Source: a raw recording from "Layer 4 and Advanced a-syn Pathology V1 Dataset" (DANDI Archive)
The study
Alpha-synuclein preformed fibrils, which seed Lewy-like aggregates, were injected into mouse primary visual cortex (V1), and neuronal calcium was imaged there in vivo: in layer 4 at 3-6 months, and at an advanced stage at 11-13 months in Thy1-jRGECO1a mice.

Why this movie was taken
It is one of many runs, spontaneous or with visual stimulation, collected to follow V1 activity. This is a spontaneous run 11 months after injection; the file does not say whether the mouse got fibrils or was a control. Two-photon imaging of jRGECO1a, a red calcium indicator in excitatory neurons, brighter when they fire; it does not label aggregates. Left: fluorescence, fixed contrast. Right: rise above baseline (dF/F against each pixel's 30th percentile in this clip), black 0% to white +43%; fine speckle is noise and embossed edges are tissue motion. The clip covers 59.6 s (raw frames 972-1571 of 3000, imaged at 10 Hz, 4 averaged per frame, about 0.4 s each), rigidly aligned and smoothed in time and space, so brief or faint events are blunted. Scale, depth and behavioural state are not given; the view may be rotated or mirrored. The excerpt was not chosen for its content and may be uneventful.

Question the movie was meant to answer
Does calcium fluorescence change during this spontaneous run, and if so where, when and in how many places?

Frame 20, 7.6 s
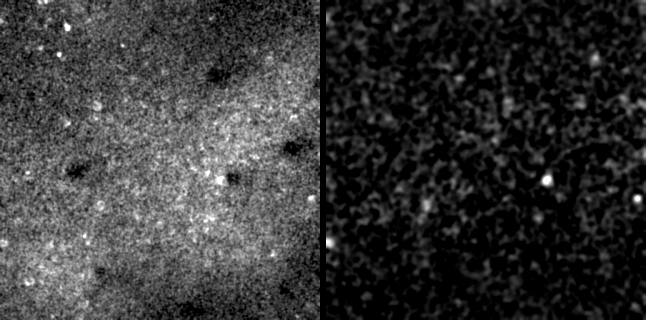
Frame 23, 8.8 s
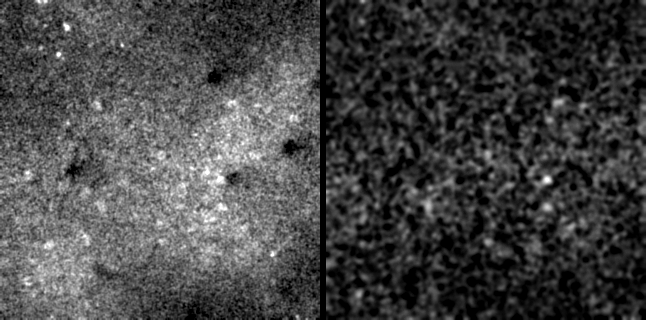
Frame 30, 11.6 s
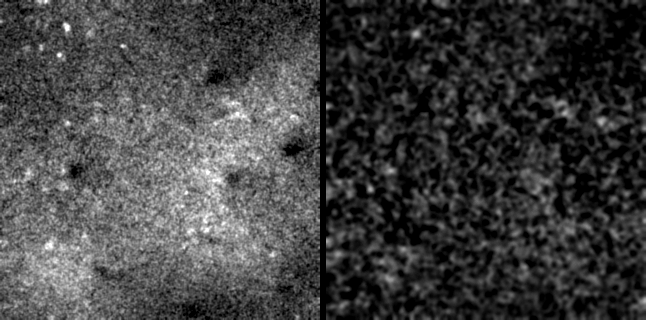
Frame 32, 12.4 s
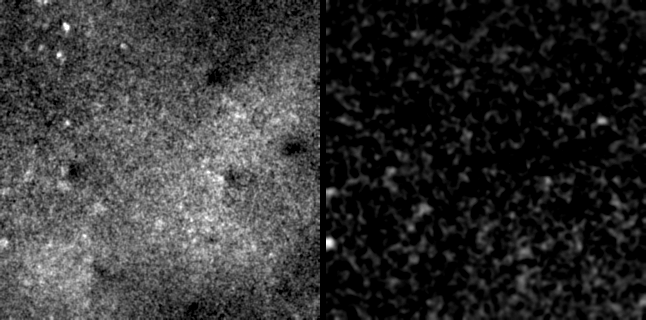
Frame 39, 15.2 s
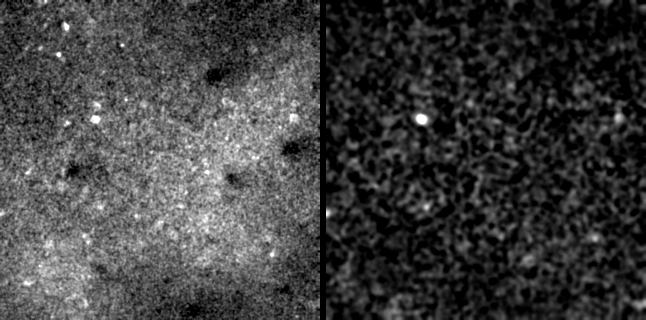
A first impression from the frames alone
A repeatedly active structure that fires when the shared neuropil signal is falling or low. Seen: this site brightens at 7.2-8.8, 12.0, about 21 and 42.4 s. Each time the diffuse signal is falling or near a low, and the site stays silent at the 10.8, 17.6, 27.2 and 30.0 s shared peaks. Established: cortical neurons differ in how strongly they follow the local population ('choristers' and 'soloists'). Inference: this may be a soloist, or a cell released when shared inhibition wanes. No neuropil was subtracted, so subtraction did not create the inverse relation. Lower contrast during shared rises could hide weak events.

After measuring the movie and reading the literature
A flashing spot, no proven link to surroundings
One small spot in one mouse's visual cortex, possibly part of a neuron, brightens about four times in a minute, but four events cannot show that it prefers moments when its surroundings are quiet, and overall its signal weakly follows theirs.

The test that would settle this finding, the full 3000-frame run, could not be done, and in this clip the tests are mixed and mostly against the claim. One compact spot beside the central dark gap brightens repeatedly. A preference for moments when the surrounding signal is falling or low is not established.

The spot rises 38% at 8.0 s and 21-27% at 12.0, about 21 and 42.8 s. Against 400 control patches, one of four rises is clear and three are probable. Motion is sub-pixel, and seven neighbouring structures do not rise together with it. Calcium activity is the likely cause; whether this is a cell body or a dendrite is inferred.

The claimed pattern is easily met. 'Falling or low' describes 73-77% of all frames, so four of four is expected in about a third of random shifts. The spot correlates weakly and positively with its surround (r=0.27; 0.04 without slow drift). Of 18 shared troughs three carry a large event, of 17 shared peaks two, with about two expected each. It is silent at three of the four named peaks; at 10.8 s it is 21% above its baseline.

Some measurements favour the claim. Detected blindly in the raw trace, seven of seven events are falling-or-low, against 5.1-5.4 expected. After subtracting the surround, events sit at low levels (p=0.01-0.11), though subtraction favours that result; in the raw trace, sets of five to seven events do not (p=0.19-0.31), while the three largest do (p=0.03). Also, the surround is high about a second before the events and then falls. These windows and thresholds are uncorrected. Four events would reveal a true trough preference only 30% of the time, so a weak one remains possible.

Averaging blurs timing but does not create an inverse relation; a one-minute excerpt can make chance look like a rule. Injected events were recovered equally at shared peaks and troughs, so weak detection at peaks does not explain the silence.

Of 24 active sites here, none couples negatively and this is the fifth weakest. One of 63 repeatedly active sites in three other spontaneous runs meets a low-and-falling criterion; this spot does not. Its own recurrence could not be tested.

The spread from weakly to strongly coupled neurons is known, nearest in mouse visual cortex (also). Release from inhibition is untested. Injection status is unknown, so nothing follows about disease. No source paper was found.

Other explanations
1. A real preference for low shared signal (about 12%, any mechanism; release from inhibition less, as inhibition was not measured). For: low level in residual events, 7 of 7 raw events falling-or-low. Against: positive overall r, no significance for 5-7 raw events, no excess at troughs.
2. Follows shared rises after about 1.2 s (about 5%). For: ring peaks precede the four events by 1.6, 1.2, 1.2 and 1.2 s (4.7% of shifts match); pre-event level high. Against: with the field median one delay is 3.2 s; chosen after looking; 42-45% of frames lie in that window; published half-decay of 0.11-0.18 s in Thy1-jRGECO1a lines does not favour a sensor lag, though decay is not rise time and the line used is unknown.
3. Motion, depth or vessel change (about 3%). Against: sub-pixel shift, neighbours not rising together, dark-gap correlation 0.06. For: gap +11% at 12.0 s, no depth measure.
4. Processing. Four-frame averaging and 1-2-1 smoothing blur timing by about a frame or more and can hide order. A fixed per-pixel baseline cannot make a site follow troughs. Ring subtraction in my residual can; the reader used none. A 59.6 s excerpt can make a chance alignment look like a rule, which is the likeliest contribution. A dim surround may also steer the eye to trough events (untested).

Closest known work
Nearest: PMC7224697 (opened in part), population coupling of about 15,000 excitatory neurons in mouse visual cortex by two-photon imaging. Same: region, method, spread of coupling. Differs: stimulus-driven, large sample, neuropil removed. Left as new: nothing established; only an unproven trough preference of one site.
PMC13171287 (opened in part): soloists and choristers as a continuum in macaque V1/V4 and their link to ON-OFF states; differs in species and use of spikes.
PMC6557841 (opened in part): neuron-network coupling by cell type in mouse V1; differs in comparing types.
PMC11934222 (opened in part): a minority of rat frontal neuron pairs anticorrelated in nonREM sleep. Closest to the inverse relation; differs in area, state, timescale and pairwise measure.
PMC5519560 (opened in part): V1 neuropil is coherent and correlates with cells; fits the positive coupling here.
PMC8643497 (opened in part): striatal fibril seeding raises spontaneous activity in S1; no trough-preferring cell in the passages read.
Okun et al. 2015, cited by the first two, was not opened.

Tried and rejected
Zero-lag, lagged, drift-removed and derivative correlations: no significant negative relation. Blind event detection at five thresholds on raw and residual traces: mixed, low level only for residual events and the three largest raw events. Positive control: two strongly coupled sites give event levels at the 93rd-95th percentile, so the test sees a phase preference when strong. Injection: 97% at peaks, 96% at troughs. Power for trough-locking: 30%. Motion and dark-gap proxies. Disc radius 3.5-6 px: r 0.21-0.36, always positive. Same-animal field match: none; same-movie control 1.0.

